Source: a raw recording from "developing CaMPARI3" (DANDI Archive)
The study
CaMPARI is a fluorescent calcium sensor that violet light converts permanently from green to red while calcium is high; its fluorescence also dims reversibly on binding calcium. To develop CaMPARI3, the authors expressed CaMPARI1 and candidate variants in mice with viral vectors and compared them by two-photon imaging of living visual cortex.

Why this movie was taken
It is one of many recordings comparing variants. Mouse phpV14-2 (P60) received CaMPARI1 variant 14 by retro-orbital injection of a PHP.N-capsid virus. Imaging was at 950 nm, 120 µm deep by the recording's name, during visual stimulation of unstored type and timing. Left: fluorescence (darker when calcium rises). Right: same area, fall below each pixel's 85th percentile in the clip, in noise units (1 black, 10 white). 150 frames, 0 to 59.6 s, 0.4 s apart, each averaging 12 raw frames (1-1800 of 9640). A 172x172 px crop of 512x512, enlarged 2-fold; scale not recorded. Crop and excerpt were placed using the authors' traces, so not a random sample. Smoothed in time and space; motion and bleaching uncorrected. Flickering mottle is noise; movement, bleaching, stray light or vessel shadows can also show. The picture may be rotated or mirrored.

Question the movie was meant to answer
Does this variant's fluorescence change in the cortex during visual stimulation, and if so where and when?

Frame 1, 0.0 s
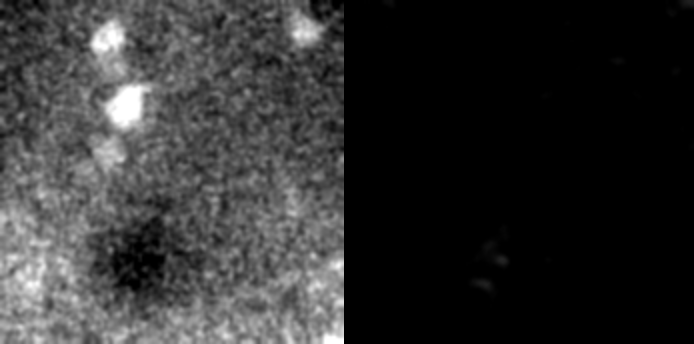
This is living mouse visual cortex about 120 µm down, probably near the layer 1-2 border, where sparse neuron cell bodies sit in a felt of dendrites and axons (neuropil). The blood-borne PHP.N virus has delivered CaMPARI1 variant 14 to some cells. A few stand out as bright, compact bodies, several in a loose row, while the grainy haze between them is probably neuropil plus out-of-focus signal. The fainter bodies beside the brightest one may express less sensor, lie partly out of focus or hold more calcium; one frame cannot separate these. The dark patch below the row lacks sensor signal, probably because a blood vessel crosses there or shadows it.

When visual input drives a neuron to spike, voltage-gated channels admit calcium, which binds the sensor and dims it, and fluorescence recovers as pumps clear the calcium. The recording asks whether this variant reports such activity, in single cells or across shared neuropil.

For now the labelled cells show no marked dimming: the fall map is empty over them, because they start above the level it uses as its reference. Its few weak marks lie on the dark patch, where noise or a vessel change is likelier than neuronal calcium. Such brightness is consistent with low calcium, but at the very start of a recording it could also mean that scanning light has not yet dimmed the sensor.

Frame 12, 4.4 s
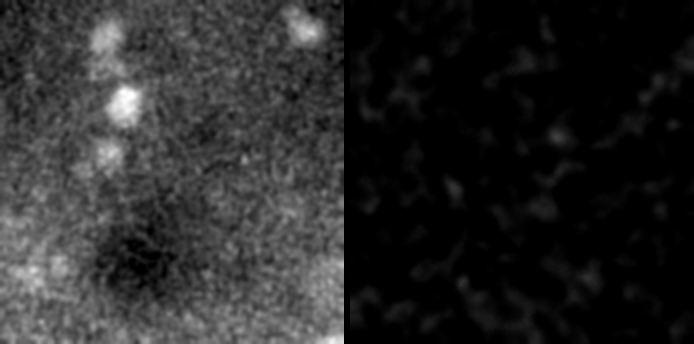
Calcium probably rises across the labelled tissue at the end of this interval: neurons and neuropil begin to dim together between about 3.6 and 4.4 s, as a shared visual drive could cause. Measured above the dark patch, the uppermost cell and the neuropil lose almost a fifth of their brightness, the brightest and far-corner cells about a seventh, and the lowest cell about 8%. The dark patch itself does not change, so the fall is not a loss of stray light. The fall map shows only weak, scattered patches because the tissue began above the map's reference level; it understates the change and hides it in the cell bodies.

A slower decline comes first. Between 2.0 and 3.2 s the uppermost cell loses about 15% and the neuropil about 8%. Early calcium is one explanation. Another is the sensor itself settling into a dimmer form under the scanning light; CaMPARI can be switched by light, and others used violet flashes to return it to its bright state before imaging (PMC6202339). A drop in excitation would also dim everything, although more evenly than this. The cells do not shift sideways measurably; a small focus change cannot be excluded. Return to the starting brightness would favour calcium.

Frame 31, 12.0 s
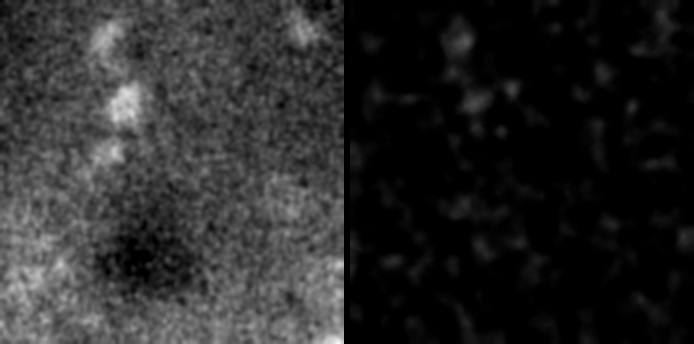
The three labelled neurons that dim most now reach low fluorescence, consistent with calcium rising in their cell bodies. The uppermost cell loses almost half its brightness above the dark patch between 4.0 and 5.2 s, the brightest cell at least 30% by 5.6 s, and the far-corner cell falls more slowly, by almost 40% at about 8 s. The neuropil also keeps falling to about 5.2 s before a small rebound. The lowest cell dips only slightly and is back by 6.0 s, so a uniform loss of excitation cannot explain the whole pattern. The map barely marks the far-corner cell because it started so far above reference.

Recovery is only partial. The brightest cell regains about a third of its loss by 9.2 s, the uppermost cell less, and the far-corner cell almost none by 12.0 s. A fast fall with slow, partial recovery could mean a spike burst followed by continued calcium and slow release from the sensor. It could also combine a calcium response with a lasting loss of sensor brightness, through bleaching or light-driven switching, which the fall map cannot separate. Visual drive is possible, but stimulus timing is unknown.

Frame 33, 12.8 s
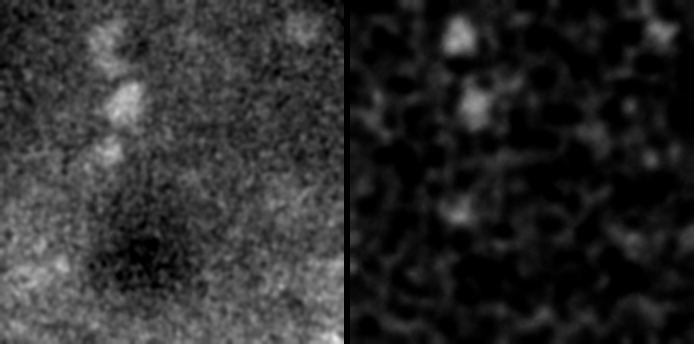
Several labelled cells dim together again within 0.8 s, as they would if shared input made them fire and admit calcium. The uppermost cell, the brightest cell and the far-corner cell all fall step by step and are lower at 12.8 s than at any earlier time or close to it. The neuropil falls with them by about 15% of its brightness above the dark patch, so dendrites and axons probably share the drive. This fall comes about 8 s after the one that began near 4 s, which raises the possibility of a repeating stimulus.

The lowest cell of the row falls only slightly, so uniform dimming of the whole field does not explain the pattern well. The fainter body beneath the uppermost cell stands out more as that cell dims; it holds its place, and the bodies do not shift sideways by more than a trace, so movement is a weak explanation, though a small focus change cannot be ruled out. A patch at the dark area's rim, where no labelled cell body is visible, may be a vessel edge or noise. Recovery of each cell in its own place would favour calcium.

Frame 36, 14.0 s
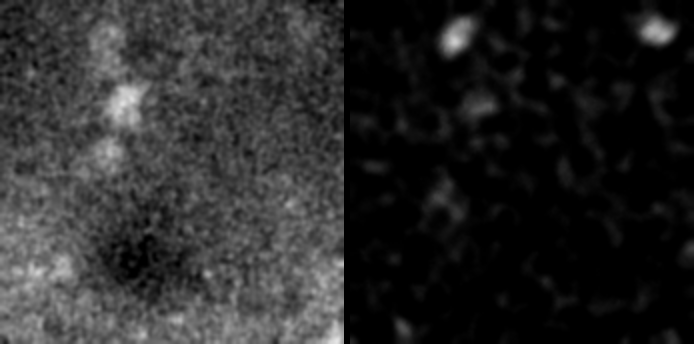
The labelled neurons now part company: calcium probably stays high in two while it falls in a third. The cell near the upper far corner keeps dimming until it almost merges with the neuropil at 14.0 s, as continued spiking would cause if calcium entered faster than pumps removed it. The uppermost cell of the row stays strongly dimmed. The brightest cell holds its dip to 13.2 s, then recovers much of its recent loss, consistent with calcium clearance after a shorter or weaker burst.

The neuropil recovers more than half of its fall over the same interval, so the shared component was brief and the remaining dimming is concentrated in particular cells. That weakens a field-wide brightness change or uniform focus shift as the sole cause, and the cells hold their positions while moving in opposite directions in brightness. The patch at the dark area's rim shifts and breaks up, which fits noise or a vessel edge better than a responding neuron.

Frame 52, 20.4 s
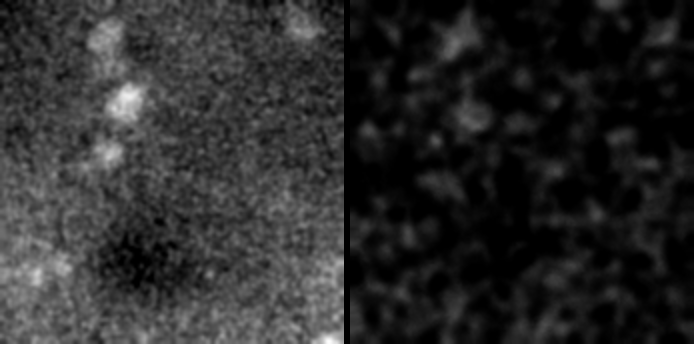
The two strongly dimmed neurons now recover together, as they would if firing eased and pumps lowered their calcium. The uppermost cell and the far-corner cell regain part of their fluorescence by 15.2 s, change little to 16.0 s and reach their brightest level of this stretch near 17.6 s, with the brightest cell doing the same. This return over 3–4 s, slower than the step down near 12.8 s, fits calcium clearance and release from the sensor. The far-corner cell reappears exactly where it had faded, which supports calcium. None of the three regains its brightness of the first few seconds, so part of the opening loss has lasted.

The same pair dims weakly again at 18.4–19.2 s while the brightest cell holds, possibly renewed firing. By 20.4 s the brightest cell and the neuropil fall too, about 8 s after the last shared fall. The lowest cell keeps its brightness through this step, so a field-wide drop in excitation fits less well than shared input to neurons and neuropil. The separate cell time courses near 14.0 s remain stronger evidence of activity than this diffuse change.

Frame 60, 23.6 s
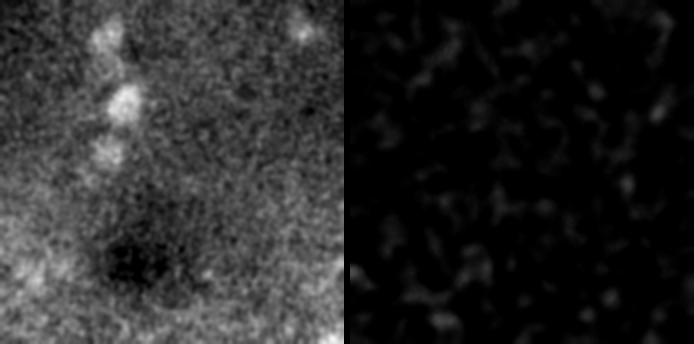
The neurons pass through a second, weaker shared response and then move back toward rest. The uppermost cell, far-corner cell and brightest cell all reach their lowest fluorescence near 20.8–21.2 s, together with the neuropil, as a brief common input could cause. The lowest cell changes much less, which argues against an even loss of excitation.

Recovery takes about 2–3 s and differs among cells. The far-corner cell brightens steadily from 21.2 s and the uppermost cell mainly after 22.8 s, and both are back at their earlier level by 23.6 s. The brightest cell regains only about a quarter of its loss by 21.6 s, pauses, and is still not fully recovered at 23.6 s. The neuropil regains about half of its fall by 21.6 s and most by 23.6 s. The order is therefore not that of the previous round, in which the brightest cell recovered first, so how long each neuron stays dim probably depends on its firing in that round more than on a fixed clearance rate. The brightest cell's fall forms a faint ring at 20.8 s, possibly cytoplasm around a sensor-poor nucleus, though noise could mimic it.

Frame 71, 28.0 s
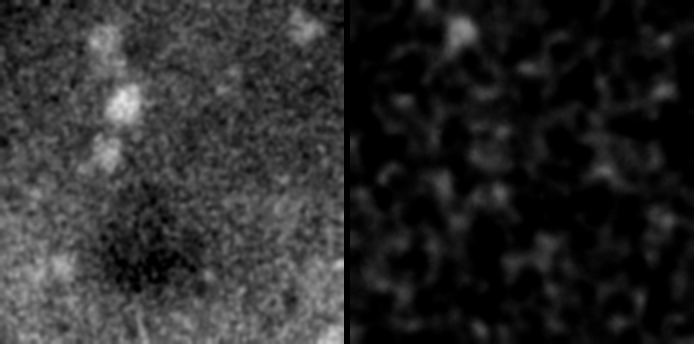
The tissue rests, then begins another round of dimming, probably a renewed shared input. The neurons and neuropil brighten or stay near reference level through 26.4 s. From 26.8 s the uppermost cell and the neuropil fall together, and by 28.0 s the uppermost cell has lost about a third of its brightness above the dark patch. The brightest cell begins to fall from about 27.6 s and the far-corner cell changes little. Spikes probably admit calcium into the uppermost neuron while weaker activity spreads among dendrites and axons; its fall shows late on the map because it starts above the map's reference.

Shared falls began near 4, 12, 20 and 26.8 s. This spacing of roughly 8 s suggests a repeating visual stimulus and makes random noise an unlikely cause. Timing is unrecorded here, but an earlier CaMPARI1 study in mouse visual cortex showed 4 s drifting gratings followed by 4 or 8 s of grey screen (PMC9871923), which would give such a cycle. Screen light leaking into the detector could follow the same rhythm, but it would also reach the dark patch, which does not follow it. The lowest cell flickers in sharpness only as much as noise allows.

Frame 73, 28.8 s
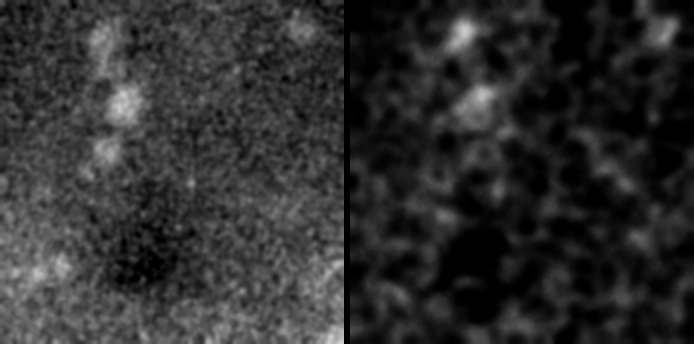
The shared response now deepens in the other two responsive neurons, as common visual drive could do if it made each cell spike at a slightly different time. The uppermost cell, already dim, falls a little further. The brightest cell, which had started to dim before 28.0 s, falls steeply to 28.8 s, while the far-corner cell drops mostly in the last 0.4 s. The far-corner cell joins last here, but only by about half a second, and in the 12.8 s round it trailed by no more than 0.4 s; a need for stronger or longer input is therefore only a guess. The lowest cell dips by about 8% of its brightness above the dark patch, no more than the neuropil, and again largely escapes.

The neuropil falls by about a tenth as well, consistent with weak calcium entry across many processes. A modest drop in excitation would add a similar even loss, and could account for the lowest cell's dip, but not for the larger, staggered falls in the three responsive cells. Those cells hold their positions throughout, so sideways movement is not the cause.

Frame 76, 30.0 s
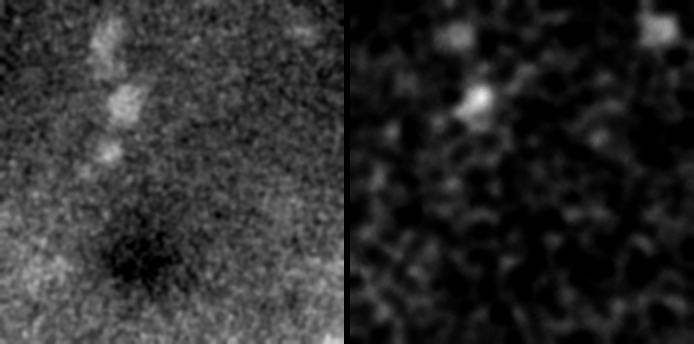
The responsive neurons now follow separate time courses, as they would if each fired for a different length of time after a shared start. The uppermost cell, first to dim, begins a slight recovery from 29.2 s onward, probably as its calcium is cleared. The brightest and far-corner cells deepen by 29.2 s and stay dim to 30.0 s, consistent with continued spiking. The neuropil reaches its lowest level at 28.8–29.2 s and recovers only slightly by 30.0 s, so shared activity probably continues alongside the cellular response. The lowest cell also reaches its own low point at 29.2 s, then turns back up; this small dip is about as large as a common loss of excitation would give.

A faint oblique streak beside the brightest cell, clearest on the fall map at 29.2–29.6 s, could be a dendrite sharing the calcium rise, though its connection is unproven and its fluorescence change is close to noise. The cell's loss is strongest on the side facing it. Opposite trends in neighbouring cells argue against one uniform brightness change.

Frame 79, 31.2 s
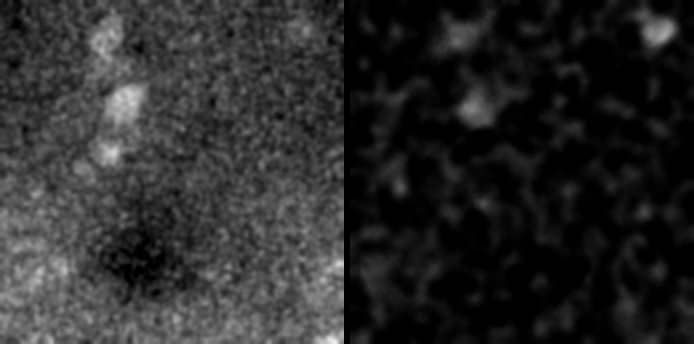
The shared response is now ending unevenly, as it would if spiking stopped in one neuron while another kept firing or cleared calcium more slowly. The brightest cell regains about a third of its loss between 30.0 and 31.2 s, which fits calcium being pumped out and leaving the sensor. The far-corner cell stays at its lowest level. It also outlasted the brightest cell near 14 s, but not in the weaker round near 21 s, when it recovered first, so longer firing or slower clearance is not a fixed trait. The uppermost cell's remaining dimming eases only slightly.

The oblique streak fades alongside the brightest cell, as a dendrite of that cell might, but the neuropil also brightens a little, so this does not prove a connection.

The lowest cell brightens while the far-corner cell stays dim, and the cell bodies hold their positions. A change in excitation or a sideways shift therefore cannot explain why one responsive neuron recovers before the other; a small local focus change remains possible but is not needed.

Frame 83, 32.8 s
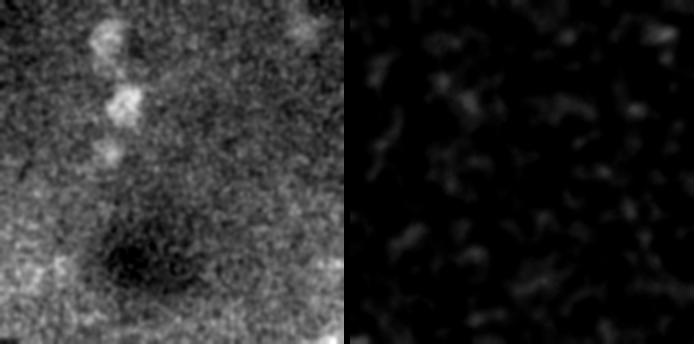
The third shared response now fades in all three neurons, as it would if firing had stopped and pumps were clearing the calcium. The brightest cell's recovery pauses from 31.6 to 32.0 s, perhaps because some firing continued, then resumes, leaving it about two thirds recovered at 32.8 s. The uppermost cell follows a similar course. The far-corner cell stays most dimmed until 32.0 s, then reappears quickly over the next 0.8 s but is still short of its earlier level. The neuropil has regained most of its loss.

The round has lasted about 6 s since its first dimming near 26.8 s, so recovery takes longer than the fall, as expected from slow calcium clearance and sensor release. If the 8 s rhythm holds, dimming should resume near 35 s.

The lowest cell varies in brightness by only a few percent over this interval and does not follow the other three, so the late recovery is cell-specific rather than a return of focus or excitation across the whole field.

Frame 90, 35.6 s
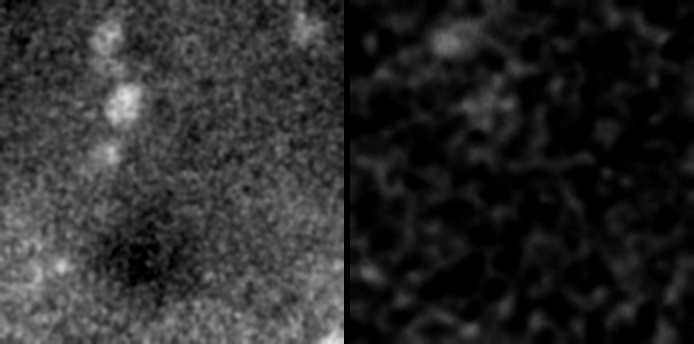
The tissue rests briefly, then starts a fourth round of shared dimming, as a repeating visual drive would produce. The cells and neuropil are brightest at 33.2–33.6 s, still short of their level before the third round in the neurons. The uppermost cell and the neuropil then begin to fall together from about 34.0 s, some 7 s after the previous onset. Small calcium rises in many dendrites and axons could cause the neuropil part.

The uppermost cell is clearly dim by 35.6 s. The brightest cell follows from about 34.8 s and has lost roughly a tenth of its brightness above the dark patch by then, while the far-corner cell has dimmed only slightly. The uppermost cell ahead of the brightest one repeats the order of the third round, perhaps because these neurons need different amounts of input to spike; neuropil and uppermost cell cannot be separated in time.

The lowest cell dips briefly at 35.2 s and turns up again as the others keep falling, so a common loss of light explains their dimming poorly. The patchy loss extending beside the brightest cell could be neuropil, a dendrite or noise.

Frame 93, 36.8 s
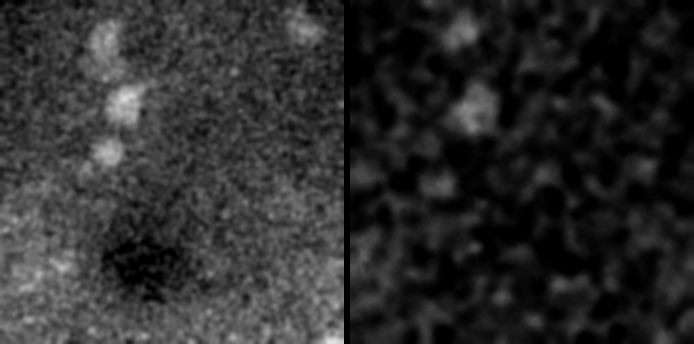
The fourth shared response now deepens in the brightest cell, as it would if the common drive made this neuron spike almost a second after the uppermost one. On the fall map its dimming starts as an oblique band along one side at 36.0 s, grows at 36.4 s and fills most of the cell body by 36.8 s, consistent with calcium accumulating over repeated spikes. The uppermost cell stays dim, and the neuropil reaches its lowest level of the round. The far-corner cell is only slightly dimmer than at rest and does not fall further.

The lowest cell becomes brighter across the same interval, so the loss in the brightest cell is not a shared drop in excitation. Neither neuron shifts sideways measurably. A new patch of loss beside the lowest cell and a coarser neuropil mesh appear at 36.4 s; the patch covers no clear cell body and is weak evidence of activity. The band could suggest a dendrite, but at this noise level its shape says little; the steady fall of the whole cell body is the firmer sign of calcium.

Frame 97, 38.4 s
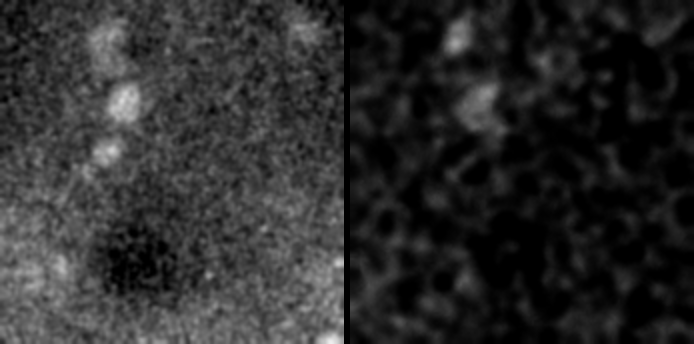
The fourth response passes its peak in the brightest cell, as it would if its spiking eased and pumps began lowering calcium. Its fluorescence is lowest at 37.2–37.6 s, then rises slightly to 38.4 s without finishing. The uppermost cell, first to dim, stays low throughout and is lowest near 38.0 s, so it probably keeps firing or clears calcium more slowly this time. The neuropil also stays low to 38.4 s, with only a brief partial rise at 37.6 s, so shared activity has not yet ended before the cellular part.

The far-corner cell brightens slightly to 37.6 s and only at 38.4 s starts to dim, still far less than in the third round at this stage. It may respond late and weakly, as cortical neurons often do when responses vary between repeats or when a repeated stimulus changes its direction.

The lowest cell falls by only a few percent after 37.2 s. The neurons hold their positions, so the narrowing, one-sided loss in the uppermost cell is more likely noise or uneven sensor within the cell than a shift of the tissue.

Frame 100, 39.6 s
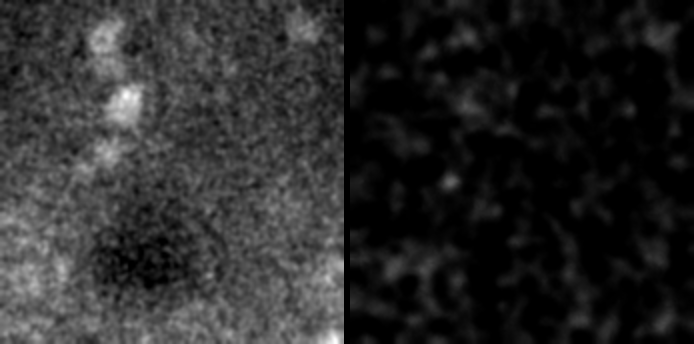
The fourth shared response now fades in the row neurons, as it would if spiking had stopped and pumps were clearing the extra calcium. The uppermost cell starts to recover at 38.8 s and has regained about half of its loss by 39.6 s. The brightest cell holds its dip to 38.8 s, then regains most of its loss in two steps by 39.6 s. The neuropil begins to brighten over the same time, from 39.2 s. As in the third round, recovery follows first dimming by more than 5 s.

The far-corner cell moves the other way: it dips to its lowest level of this round at 38.8 s and stays low as its neighbours recover. The fall is about half the size of its third-round response and near the limit of the noise, so a late, weak calcium rise is possible but not certain. Its opposite course argues against a shared change in focus or excitation.

The neuropil was lowest near 12.8, 20.8, 29 and 36.8 s. If a regular stimulus drives the rounds, the next low should fall near 45 s.

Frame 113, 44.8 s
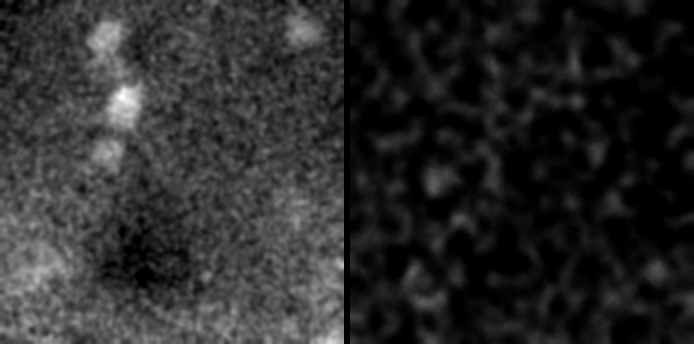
The tissue recovers fully from the fourth round, then dims again as a fifth shared input arrives. The responsive neurons brighten to 42.8–43.6 s, their brightest since about 26 s or earlier, and the map is emptiest at 42.4–43.2 s, as expected with low calcium. The far-corner cell's slight loss at 39.6 s clears in the same period, which fits a weak, late response in the fourth round.

From about 44.0 s the neuropil, the uppermost cell, the brightest cell and the far-corner cell all fall. By 44.8 s the uppermost cell has lost about 18% of its brightness above the dark patch and the others about 8–14%. The map shows mainly a mesh because the cells start from above its reference level. The fall comes about 8 s after the low near 36.8 s, so the rhythm continues.

The lowest cell loses about 13% too, so at this moment a common loss of excitation or a small focus change could explain much of the fall; the uppermost cell's larger loss fits it less well. Continued, unequal dimming of the neurons would favour calcium.

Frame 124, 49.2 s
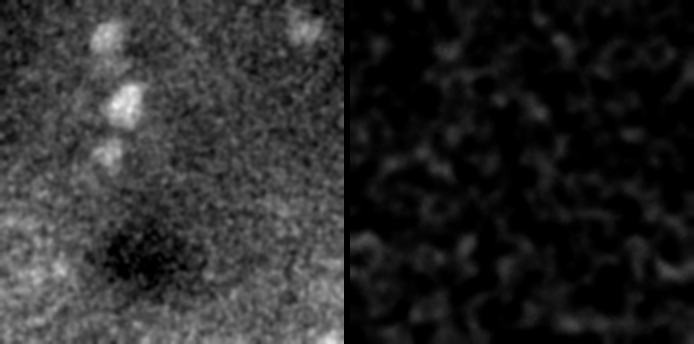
The fifth shared input recruits the responsive neurons weakly, so their calcium probably rises above resting level for a few seconds. The uppermost cell falls to its low at 46.4 s, about a quarter below its level before the round, and recovers by 47.6–48.0 s. The brightest cell is lowest at 46.0 s, about 16% down, and recovers from 46.8 s. The far-corner cell falls by about a quarter, is lowest at 47.6 s and returns only by 49.2 s. The neuropil is lowest at 45.2 s, as the 8 s rhythm predicts, and partly recovers by 47.2 s.

The lowest cell turns back up from 45.2 s while the three neurons go on falling, so a field-wide loss of light cannot account for their later dimming. The far-corner cell again outlasts the brightest one, as it did near 14 and 31 s, perhaps because it fires later or clears calcium more slowly. The responses are smaller than in the third round. Weaker drive, adaptation or a less effective stimulus direction could explain this. A slight neuropil dip at 48.4–48.8 s has no clear cellular partner.

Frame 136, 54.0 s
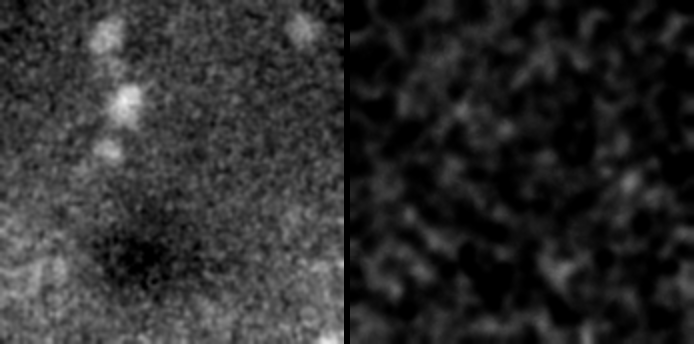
The responsive neurons stay near rest through 53.2 s, apart from a small dip in the uppermost and far-corner cells near 52 s; then neurons and neuropil dim together, as a new shared input could cause. Between 53.2 and 54.0 s the neuropil loses about 15% of its brightness above the dark patch, the far-corner cell about as much, the uppermost cell about 12% and the brightest cell about 9%. On the fall map this appears as a mesh that spares the core of the dark patch, with little to mark the cells, because they fall in proportion to their surroundings.

This fall comes roughly 9 s after the previous shared one, so it fits the rhythm loosely. The lowest cell loses about 8% too. Such an even loss is weaker evidence of spiking than earlier rounds: a brief drop in excitation or a focus change could dim all sensor-bearing tissue in this way, while weak calcium entry into many processes would do so as well. Dimming that persists in the uppermost cell next would favour calcium.

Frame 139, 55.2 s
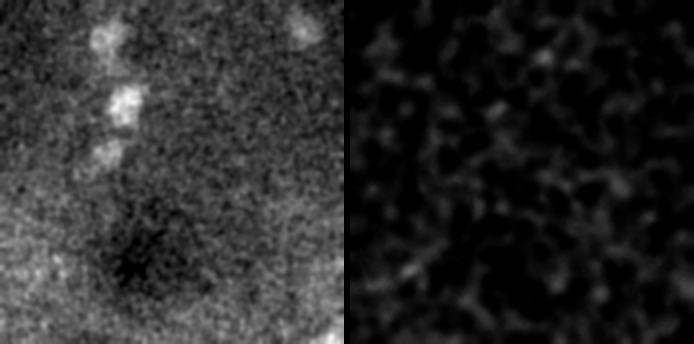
The shared dimming peaks at 54.4 s and is largely reversed by 55.2 s in the row neurons, so no lasting calcium rise is seen in the cell bodies. The uppermost cell, the brightest cell and the far-corner cell reach their low together with the neuropil and brighten together within 0.8 s. The neuropil regains about half of its fall. Earlier rounds recovered over 2–4 s, with each neuron on its own time course; this quick, common return lacks that signature.

A small, brief input could have raised calcium slightly in many dendrites and axons, and in the cell bodies with few or no spikes. A short field-wide drop in excitation or a focus change explains it equally well, because the lowest cell also dips and returns. The uppermost cell does not show the persistent loss that would have favoured calcium. Faint edge marks on the brightest cell change sides between frames, as noise would, and its position does not shift measurably. A neuropil dip on its own therefore does not establish a neuronal response, even when it arrives near the expected time.

